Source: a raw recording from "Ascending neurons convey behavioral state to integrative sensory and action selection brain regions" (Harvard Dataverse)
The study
The authors screen Drosophila ascending neurons, which project from the ventral nerve cord to the brain, imaging their axons while tethered flies behave on a ball, spontaneously or after CO2 puffs.

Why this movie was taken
It is one of 50 such videos, one per driver line; different lines label different neurons and are not controls for each other. Adult female, SS43652 split-Gal4 driving OpGCaMP6f (cyan, calcium) and tdTomato (red, activity-independent); whitish where both are bright. Top: side camera, fly facing right, scale unknown. Bottom: simultaneous two-photon cross-section of the neck connective, about 0.13 µm/pixel horizontally, vertical scale unknown. White outlines and magenta numbers (0-4) are the authors' axon ROI marks and can hide part of an axon. 300 frames at 30 frames/s, 0 to 9.97 s; the two-photon image updates only about 4.3 times/s. No CO2 puff is recorded. This is an excerpt (seconds 3-13) of a compressed 150 s composite, chosen automatically from fluorescence traces. Speckle is noise and can mask small changes; black or warped margins are probably padding or motion correction. The fastest steps are barely resolved.

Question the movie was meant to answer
What does the fly do, and does fluorescence in the marked axons change in relation to it?

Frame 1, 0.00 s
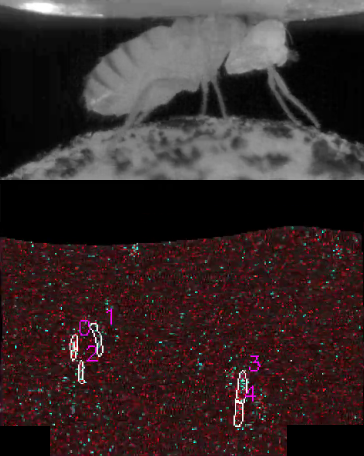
Ascending neurons carry news of the body to the head: their cell bodies and dendrites lie in the ventral nerve cord, near the leg and abdominal circuits, and their axons climb through the neck connective to the brain. From other work, such neurons can tell the brain whether the fly is walking, resting or grooming, which helps it interpret sensory input and choose its next action. Here split-Gal4 labels a small set of them, cut across in the neck, with axons 0-2 on one side of the connective and 3-4 on the other, probably left and right members of the same type. Spikes open voltage-gated calcium channels, and calcium entering the axon brightens OpGCaMP6f within a fraction of a second, then fades more slowly. tdTomato ignores calcium, so it shows whether an axon has merely moved in the imaging plane.

The fly now stands propped on the ball, its visible legs reaching the surface and its abdomen held clear, a posture that fits rest, although one frame cannot exclude slow stepping. The axons appear to be near baseline calcium: OpGCaMP6f inside the outlines hardly rises above the noise, with only a few brighter specks in axon 3, too few to call activity.

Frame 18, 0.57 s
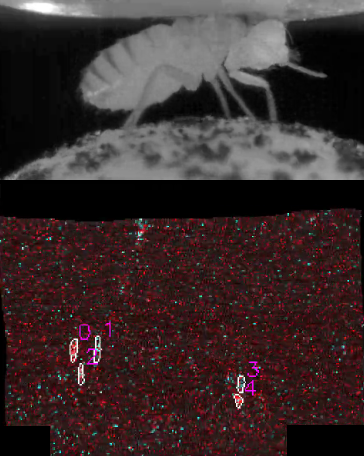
The fly leaves its still stance and resets its legs, as motor circuits in the ventral nerve cord lift some legs while others bear load. The forefeet are drawn back within the first 0.1 s. A middle leg then swings clear of the ball and lands farther forward by 0.27 s, and after a pause one foreleg lifts and reaches ahead of the head. The ball's surface shifts slightly toward the head, the reverse of forward walking, so this looks more like a backward adjustment or a pause before a new action than forward walking. The raised foreleg could be starting a step, a search or grooming.

The axons show no clear calcium rise with these movements: OpGCaMP6f stays near the noise, including in axon 3. tdTomato stands out more in axons 0 and 4, which probably means the shifting neck brought them better into the imaging plane. Single leg movements therefore do not visibly recruit these neurons yet, though a weak or delayed response could be hidden.

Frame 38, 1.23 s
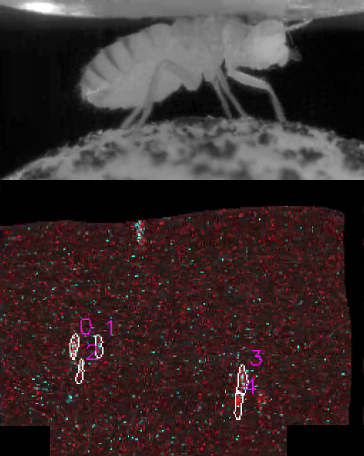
The fly's raised foreleg was completing a reach: by 0.67 s it has landed on the ball ahead of the head. By 0.80 s a foreleg is held up in front of the face; by 0.90 s both are planted close together. After a pause to about 1.13 s, one foreleg lifts again, reaching over the front of the head towards the holder while the other stays planted. The middle and hind legs mostly bear load, and the ball shows little net travel, so ventral nerve cord circuits are probably moving the forelegs largely independently of a walking rhythm. This looks more like searching or pushing than walking; repeated rubbing, which would show head grooming, is not seen.

OpGCaMP6f stands out slightly in axon 1 around 0.80-1.00 s, then fades. This is probably a single two-photon update, too little to call a calcium transient. tdTomato also shifts around axons 3 and 4, consistent with neck movement. Foreleg reaching alone has not clearly recruited these axons.

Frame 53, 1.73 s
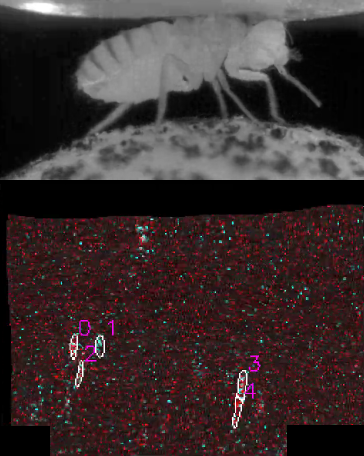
The fly shifts backward briefly, then resumes foreleg reaching from a braced stance. By 1.33 s the raised foreleg has landed ahead, one rear leg stands farther forward, and the ball surface has turned toward the head. The ball then nearly stops while a hind leg extends rearward, probably as a brace. A foreleg lifts again by 1.40 s; near 1.57 s one is raised before the face as the other reaches down, and by 1.73 s one is held out in the air. This repeated, uneven reaching still favours searching or pushing at the holder over walking.

Axon 1 may now carry slightly more calcium: its OpGCaMP6f stands out over about three successive two-photon updates, without a matching tdTomato increase. Axon 3 shows a weaker, less steady signal. That makes single-update noise a less secure explanation for axon 1's earlier flicker. Still, neck movement continues and the signal is barely above the speckle, so a link to the backward shift or reaching remains a guess.

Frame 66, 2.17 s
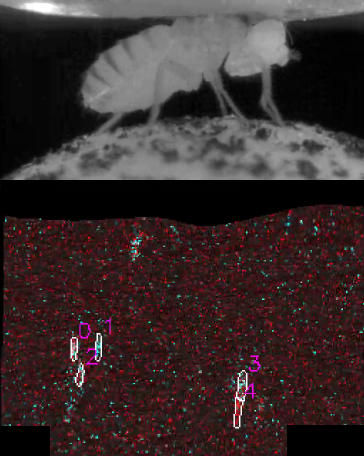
The fly stops reaching and braces on all its visible legs, then shifts its posture. The raised foreleg sweeps up in front of the face at 1.80 s and by 1.87 s is planted beside the other. By 2.03 s the abdomen has curved down toward the ball, probably through its ventral muscles. Over the same period the ball turns slowly toward the tail and the planted middle legs and a hind leg travel back with it, without a clear swing, so the legs seem to be pushing together rather than stepping. This is a small forward push, opposite to the earlier backward shifts, and favours bracing or pushing over grooming.

In the one new two-photon update, axon 1's OpGCaMP6f is stronger than in any update so far, around the time the abdomen lowers. Axon 3, on the other side, stays as mixed with tdTomato as it was while the forelegs were reaching, so nothing suggests a response shared by both sides. A brief calcium rise in axon 1 is possible, but a single update could equally reflect noise or a shift in the imaging plane.

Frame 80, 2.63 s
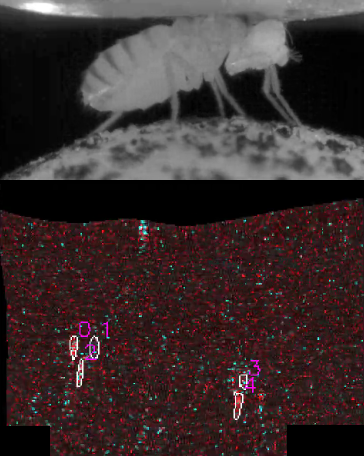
The fly reverses its push and shifts backward, this time with stepping as well as bracing. From 2.17 to about 2.57 s the ball turns toward the head, carrying a planted foreleg and a rear leg forward with it. Meanwhile a middle leg lifts by 2.40 s and lands farther back by 2.57 s, the swing direction expected of a backward step. One foreleg first sets its foot back, then reaches out ahead at 2.47 s and lands beside the other, so a foreleg reach overlaps the step. The ball then slips slightly back by 2.63 s with the visible legs planted. Leg circuits in the ventral nerve cord are probably producing a short bout of backward stepping.

Axon 1's faint OpGCaMP6f signal fades rather than grows, and axon 3 shows only scattered specks around its outline. This weakens the earlier suggested link to backward shifts. tdTomato remains clear in axons 0 and 4, but the neck tissue deforms again, so axon 1's loss could reflect falling calcium or movement.

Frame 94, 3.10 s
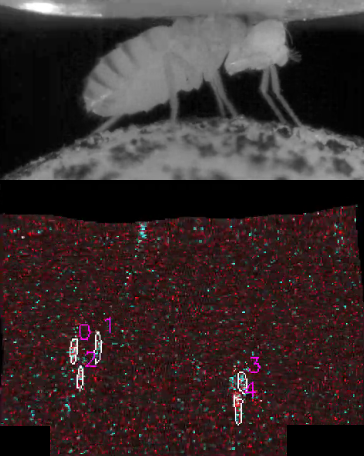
The fly settles into a braced pause after its backward step: the visible legs bear load, no clear step cycle appears, and the ball hardly turns. Small adjustments continue. The planted forefeet drift slightly apart, a middle foot ends a little farther back, and the abdomen tip curls slightly down and forward, probably through its ventral muscles. Motor circuits in the ventral nerve cord thus seem to be holding posture rather than driving walking.

Axon 1 regains faint OpGCaMP6f at the next two-photon update and keeps some at the one after. This quick return suggests that the dimming at 2.63 s came partly from noise or neck movement rather than from lost calcium. Axons 0 and 3, on opposite sides, both shift slightly from tdTomato toward OpGCaMP6f in the two updates and sit a little above their average while the legs were moving. A small bilateral calcium rise as the legs come to rest is therefore possible, but it barely leaves the earlier spread and only two updates bear on it.

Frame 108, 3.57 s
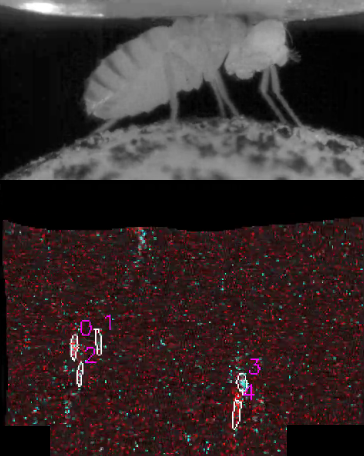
The fly holds its braced pause: ventral nerve cord circuits keep every visible leg planted, the ball barely turns, and the abdomen stays lowered. The mouthparts lie flat against the head until about 3.50 s, then bulge down beneath it from 3.53 to 3.57 s. This is probably the start of a proboscis extension, although so small a bulge could still be a local mouthpart adjustment. The connective is displaced strongly at about 3.1 s and returns by about 3.4 s while the legs and mouthparts stay still, so head or internal muscles can move the neck tissue without stepping.

Axon 3 ends with a more compact, brighter OpGCaMP6f signal than in any earlier update, without a matching tdTomato gain, so a calcium rise is plausible. It appears just before the mouthparts visibly move, so it cannot be feedback from the visible extension. Axon 0 does not rise with it, and axon 1 is still visible in the first new update but dims in the second. With one update supporting axon 3's rise and the tissue just displaced, an imaging-plane shift remains possible.

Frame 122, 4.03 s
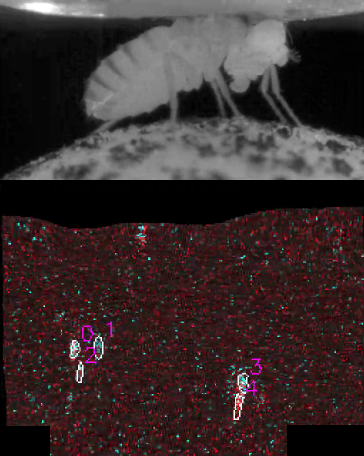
The fly extends its proboscis while the rest of its body stays braced: the bulge seen at 3.57 s grows into a rounded lobe that is farthest out at about 3.83 s and has been partly drawn back by 4.03 s. From other work, proboscis motor neurons lie in the subesophageal zone of the brain (PMC5315463), so the head can run this action while nerve cord circuits hold posture; here every visible leg stays planted and the ball is nearly still.

Calcium now appears to be up on both sides. Axon 0 gains OpGCaMP6f over tdTomato in both new two-photon updates, the first time it has clearly left its earlier range, and axon 3 holds the high level it reached just before the extension. Axon 1 stays about as before. The neck tissue is displaced a little in the first update but is back in place in the second, where both signals remain, so movement alone is a poor explanation, and ball walking cannot account for it. The rise could accompany the proboscis movement or the quiet braced state around it.

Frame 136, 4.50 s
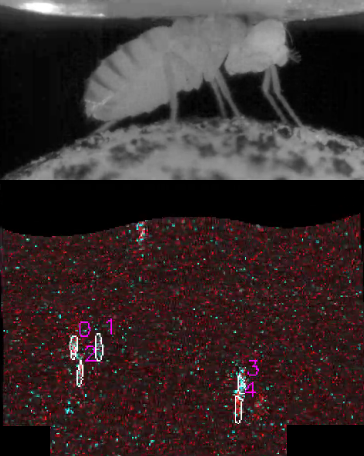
The fly folds its proboscis back in: the lobe beneath the head keeps rising from 4.03 s, is mostly withdrawn by about 4.17 s, and lies flat by 4.50 s. The movement out and back took roughly 0.6 s, which fits a brief motor action better than a resting mouthpart posture. Muscles driven from the brain probably folded it away, while nerve cord circuits kept every visible leg planted and the ball nearly still.

Axon 3 stays strongly filled with OpGCaMP6f through both new two-photon updates, although the proboscis is already in for the second. Axon 0 also keeps most of its gain over tdTomato, and axon 1 hardly changes. The axons lie in almost the same place in both updates, so an imaging-plane shift is a weaker explanation than before. Calcium on both sides therefore seems to outlast the extension, through slow indicator decay or continued firing, and does not simply follow the extended posture.

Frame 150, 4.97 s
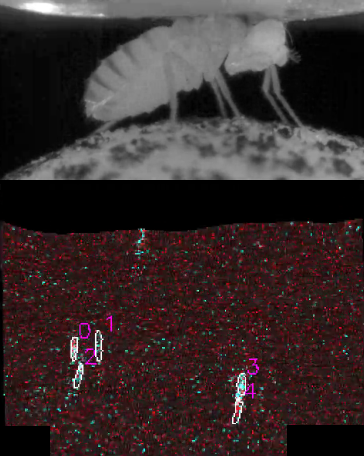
The fly holds still after retracting its proboscis: nerve cord circuits keep all visible legs planted, the ball barely turns, the abdomen stays lowered, and the mouthparts remain folded without another clear extension. This is posture maintenance, with no new action that could explain a change in the axons.

Axons 0 and 3, on opposite sides, both weaken in the first new two-photon update, though they stay above their level while the legs were moving. In the second, axon 3 recovers fully and axon 0 partly. So fast a fall and recovery probably includes noise or a small shift of the imaging plane rather than a complete calcium cycle. Axon 2 shows distinct OpGCaMP6f for the first time in the second update, without a matching tdTomato gain. Raised calcium on both sides thus persists during stillness between mouthpart movements, which favours a sustained state signal over one tied to the moment of extension. Unseen muscle tension could also contribute.

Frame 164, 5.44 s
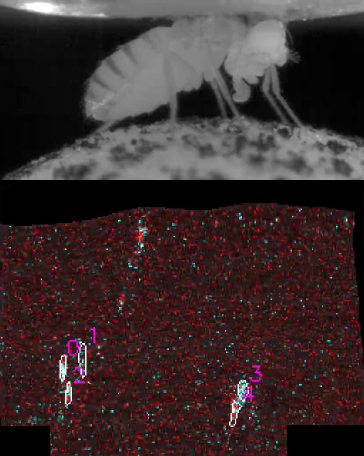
The fly extends its proboscis again, farther than before: the mouthparts begin to drop at about 5.20 s, the folded segments swing out by 5.27 s, and the tip reaches well below the head by 5.37 s and stays out at 5.44 s. Legs and ball remain still, so motor neurons in the brain are probably unfolding the mouthparts while nerve cord circuits hold posture. No food is visible, so the trigger is unknown.

Axon 0 gains OpGCaMP6f relative to tdTomato, as it did during the earlier extension, and keeps it over both new two-photon updates. Axon 3 weakens in the first, then becomes broader and brighter in the second. This repeat strengthens a possible proboscis link on both sides, but axon 0's gain appears before visible extension, so early muscle tension or a preparatory signal could contribute. Extension also coincides with a strong neck displacement that brightens tdTomato in a midline structure, so axon 3's rise may be partly an imaging-plane shift.

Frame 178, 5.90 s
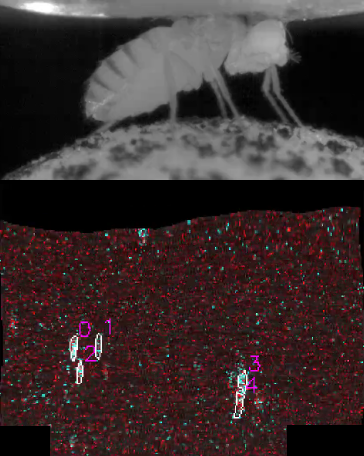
The fly folds its proboscis back in after an extension of about 0.6 s, similar to the first. The tip stays low at 5.50 s, starts rising by 5.60 s, is well up by 5.74 s and is tucked in by 5.84 s. Legs and ball stay still. The brain's proboscis motor circuits are thus probably running brief extend-and-retract cycles while nerve cord circuits hold the stance.

Axon 3 keeps strong OpGCaMP6f through both new two-photon updates, during late extension and retraction alike. Axon 0's gain over tdTomato weakens in the first update, then returns in the second as the mouthparts retract, and axon 2 carries some signal in both. Calcium on both sides therefore outlasts extension, weakening a simple match to the extended posture. The connective shifts back toward its usual place before the first update and then holds there, so movement may explain axon 0's dip but hardly the persistence afterward.

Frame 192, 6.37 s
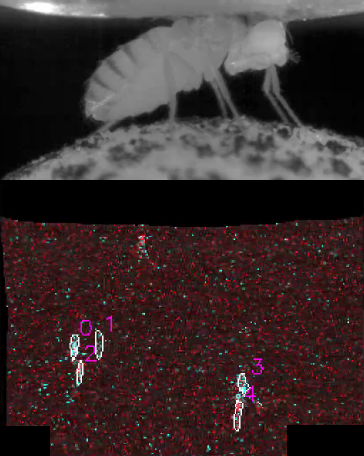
The fly returns to a braced hold after its second proboscis cycle: nerve cord circuits keep every visible leg planted, the abdomen stays lowered and the ball barely turns. The mouthparts remain tucked, with only a slight change in contour under the head by 6.37 s. This could be a small mouthpart adjustment, but it is not a clear third extension.

Axon 0 keeps OpGCaMP6f through both new two-photon updates. It is mixed with tdTomato in the first and dominates it in the second, about 0.4 s after the mouthparts folded in. Axon 3, on the other side, also stays filled in both and is slightly stronger in the second. Axon 2 loses its signal in the first update and regains it in the second, so its flicker is probably noise or movement. The axons lie in nearly the same place in both updates. Raised calcium on both sides thus continues while neither legs nor mouthparts move, which suggests continued firing or a slowly decaying signal rather than a response to each movement.

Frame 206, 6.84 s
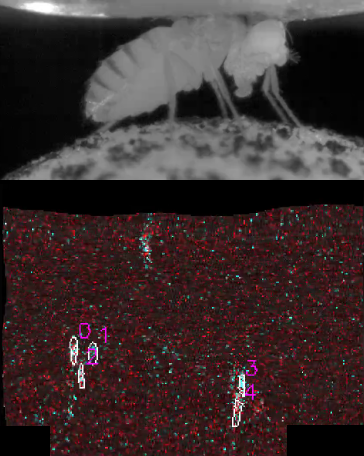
The fly begins a third proboscis extension from the same braced stance. The mouthparts are still tucked at 6.57 s, bulge slightly beneath the head at 6.63 s, drop clearly by 6.70-6.77 s and reach farther down by 6.84 s, while the legs and ball stay still. The three clear extensions start about 1.5-1.6 s apart, so motor circuits in the brain may be running a slow rhythm, without visible food as a trigger.

Axon 3 keeps its OpGCaMP6f in both new two-photon updates, before and at the start of mouthpart movement, without a further rise. Axon 0 shows a little more tdTomato than before but still carries more OpGCaMP6f than it did while the legs were moving, and axon 2 also holds some signal. Calcium thus stays raised on both sides across the onset instead of jumping with it. This fits a signal that spans the whole bout better than a command or feedback burst for each extension.

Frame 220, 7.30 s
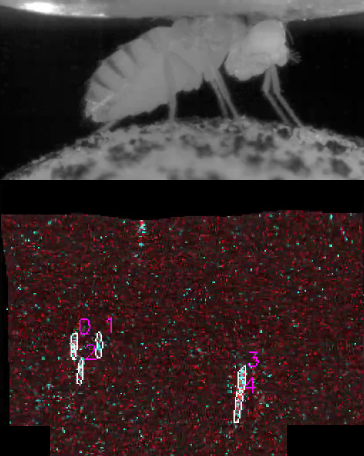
The fly completes its third proboscis cycle: the mouthparts are farthest down at about 6.93-6.97 s, are rising by 7.07 s, and are mostly withdrawn by 7.23 s, with a low bulge left at 7.30 s. This extension also lasted about 0.6 s, with legs and ball still. Three cycles of similar length favour a repeated motor program, probably run by proboscis circuits in the brain while nerve cord circuits hold the stance.

Axon 3 keeps strong OpGCaMP6f in the first new two-photon update, during extension, and a somewhat patchier signal in the second, as the mouthparts retract; the drop is within its usual fluctuation. The other side stays raised too: axon 0 carries OpGCaMP6f in both updates and axon 2 gains some in the second. Axon 1 is weaker during extension and stronger with retraction, a brief flicker that coincides with the connective being displaced and returning. Neither side follows the mouthparts in and out, so the axons seem to carry a sustained signal through this cycle.

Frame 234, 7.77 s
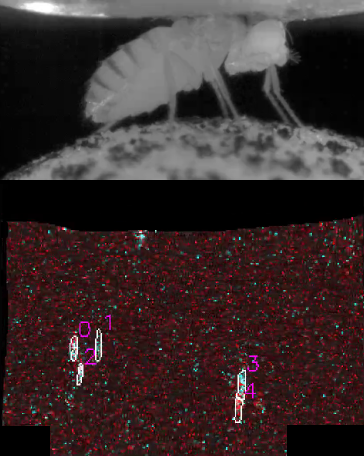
The fly stays braced after its third proboscis cycle: nerve cord circuits keep the visible legs planted and the ball still. The mouthparts, still slightly bulged beneath the head at 7.30 s, fold up by about 7.4 s and lie flat through 7.77 s. This small upward movement is the end of retraction rather than a fourth extension.

Axon 3 keeps strong OpGCaMP6f in both new two-photon updates, without a new extension. Axons 0 and 2, on the other side, stay raised as well, with axon 0 slightly lower in the second. The axons keep nearly the same position in both, and tdTomato shows no matching gain, so this looks like calcium rather than a plane shift. It supports a signal that continues between proboscis movements, through continued firing or slow decay. Axon 1 dims in the first update and recovers in the second; so brief a change in one axon is probably noise.

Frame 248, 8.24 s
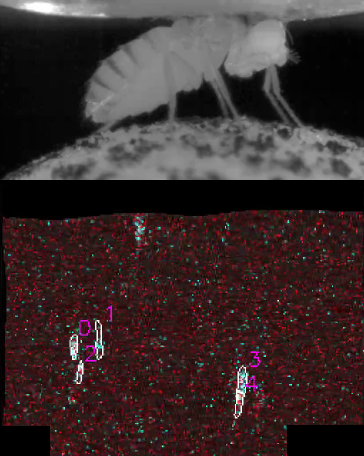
The fly stays braced, with its legs planted and the ball nearly still, and may be starting a fourth proboscis extension. The mouthparts remain folded through most of the interval, then bulge slightly lower beneath the head by 8.24 s. This comes about 1.6 s after the third extension began, close to the earlier spacing, so the proboscis circuits in the brain may be continuing their slow rhythm. The movement is still too small to be certain of a full extension.

Axon 3 keeps OpGCaMP6f through both new two-photon updates, mixed with tdTomato, and axon 0 holds its gain on the other side. Axon 2 is filled in the first update and weaker in the second; axon 1 keeps signal in both, toward its lower end in the second. The marked axons hold nearly the same place throughout. Calcium thus stays raised on both sides for the whole gap between extensions rather than switching on with each.

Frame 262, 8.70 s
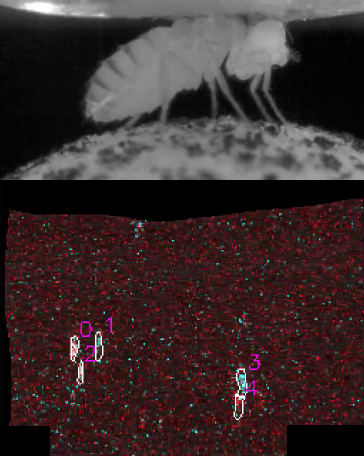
The fly completes a fourth proboscis cycle, and nerve cord circuits end the long leg hold before it finishes. The slight bulge at 8.24 s was the start of the extension: the mouthparts drop by 8.30 s, reach fully down at 8.40-8.47 s and are nearly folded by 8.70 s. From about 8.47 s the ball turns toward the tail, the planted forefeet and one middle foot travel back with it, and another middle foot and a hind foot move forward. This opposed leg movement suggests a small forward push or the first step of walking.

Axon 0's sustained OpGCaMP6f falls sharply between the two new two-photon updates, back toward tdTomato, and axon 2 weakens with it. The fall appears as the legs start to move, before the proboscis is fully in, and the axons have hardly shifted position, so calcium on this side is probably dropping. Axon 3, on the other side, stays compact and bright, so the two sides part at the end of the bout. Axon 1 shows no clear change. Renewed leg movement and the end of proboscis cycling overlap here, so either could accompany the fall.

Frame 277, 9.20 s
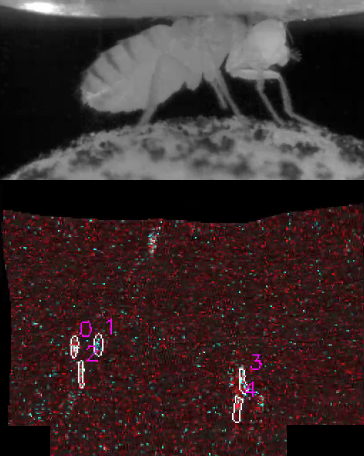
The fly breaks its long braced stance and takes a forward step, as nerve cord circuits shift from holding the legs to swinging and loading them. After a near-still pause to about 8.94 s, the abdomen lifts off its lowered position by 9.04 s. One foreleg is raised ahead of the face at 9.07-9.10 s and by 9.14 s has landed ahead of the other, while the ball turns toward the tail. By 9.20 s one middle foot is off the ball and the rear legs have been repositioned. The bar beneath the head is a raised foreleg segment rather than a fifth proboscis extension. With about one step cycle visible, sustained walking is not yet shown.

Axon 3 is still bright in the first new two-photon update, when the connective is displaced, then falls to the level it had before the braced bout. Axons 0 and 2 are low as well. In the updates that follow, the axons are back in their usual position, so the loss is hard to explain by movement through the imaging plane; calcium has probably fallen on both sides. Stepping does not recruit these neurons, and if anything they quieten as the legs start to move.

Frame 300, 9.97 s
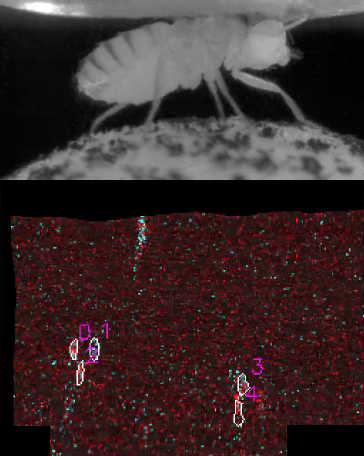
The fly does not go on to walk; it returns to the foreleg reaching seen early in the movie. One foreleg leaves the ball by 9.24 s, sweeps ahead of the face and lands by about 9.54 s; a foreleg lifts again by 9.60 s and lands by about 9.80 s, and by 9.97 s one reaches over the head to the holder. The middle legs mostly stay planted, a hind leg braces rearward and the ball rocks back and forth without net forward travel, so nerve cord circuits are again moving the forelegs without a walking rhythm. This favours searching or pushing at the holder over grooming.

The axons are back to their early state: axons 0 and 4 show mainly tdTomato in all three new two-photon updates, axon 3 is low and mixed, and axon 2 is weak. Axon 1 keeps the modest OpGCaMP6f it has carried throughout. Across this excerpt, axons 0 and 3, on opposite sides, and more weakly axons 2 and 4, hold raised calcium while the fly stands braced and repeatedly extends its proboscis, and lose it when the legs move again. The signal does not follow single extensions, and one bout cannot separate proboscis activity from rest.

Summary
Ascending neurons carry information about the body from the ventral nerve cord to the brain. Calcium entering their axons during spiking brightens OpGCaMP6f, while tdTomato helps reveal movement through the imaging plane. From about 0.1 to 2.6 s the fly moves its legs unevenly: the forelegs reach ahead and toward the holder, and the body makes small pushes, with one short backward stepping bout at 2.2-2.6 s. From about 2.7 to 8.4 s nerve cord circuits hold the legs planted and the abdomen stays low. During this hold the proboscis begins four extensions, at about 3.5-4.2, 5.2-5.8, 6.6-7.3 and 8.2-8.7 s, probably driven by motor neurons in the brain; the legs start moving during the last. The fly then pushes forward slightly, takes about one step by 9.2 s, and returns to foreleg reaching. Axon 3 brightens at about 3.4 s and axon 0, on the other side, at about 3.6 s. Both stay raised, with brief dips, until axon 0 falls at about 8.5 s and axon 3 by 9.0 s. Axons 2 and 4 change in the same direction but more weakly, and axon 1 does not.

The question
Yes, fluorescence changes with behaviour, though one bout leaves the cause open. During the bout, OpGCaMP6f brightness inside the outlines averages about 35% higher in axon 3 and 20% higher in axon 0 than before it, then returns. tdTomato in axon 3 hardly changes, so movement through the plane is a poor explanation there; in axon 0 it falls by about 15%, so part of that shift could be positional. The signal is equally strong during and between extensions, so it reports the braced, proboscis-extending state rather than each movement. Stepping and reaching bring no rise in these axons. A smaller rise may begin when the legs stop at about 2.7 s, so rest, lowered abdomen and proboscis activity cannot be separated.

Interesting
1. The proboscis extends about every 1.5-1.6 s without visible food. A slow central rhythm could drive it, or internal state could. Regular proboscis extensions also occur in tethered flies during sleep (PMC10881036), but six seconds of stillness cannot show sleep. I am confident of the spacing over four cycles, but not of its cause. Longer recordings in fed and starved flies, scored for arousal, would test this.

2. Calcium stays raised between extensions. These neurons may integrate repeated proboscis movements, or signal quiet stance or abdominal posture. The sustained rise is clear, but its cause is a guess. Comparing rest with and without extensions across many bouts, and fixing the proboscis, would separate them. Axon 0 falls while the abdomen is still low, which argues mildly against abdominal posture.

3. The connective is displaced while the legs are nearly still, at about 3.1 s, before the mouthparts first bulge, and again at about 8.7 s. Muscle tension or gut movement may pull on it and imitate brief neural signals. I am fairly sure of the displacement, less of its source. Imaging a calcium-insensitive green fluorophore in these axons would show how much of the single-update flicker is movement.

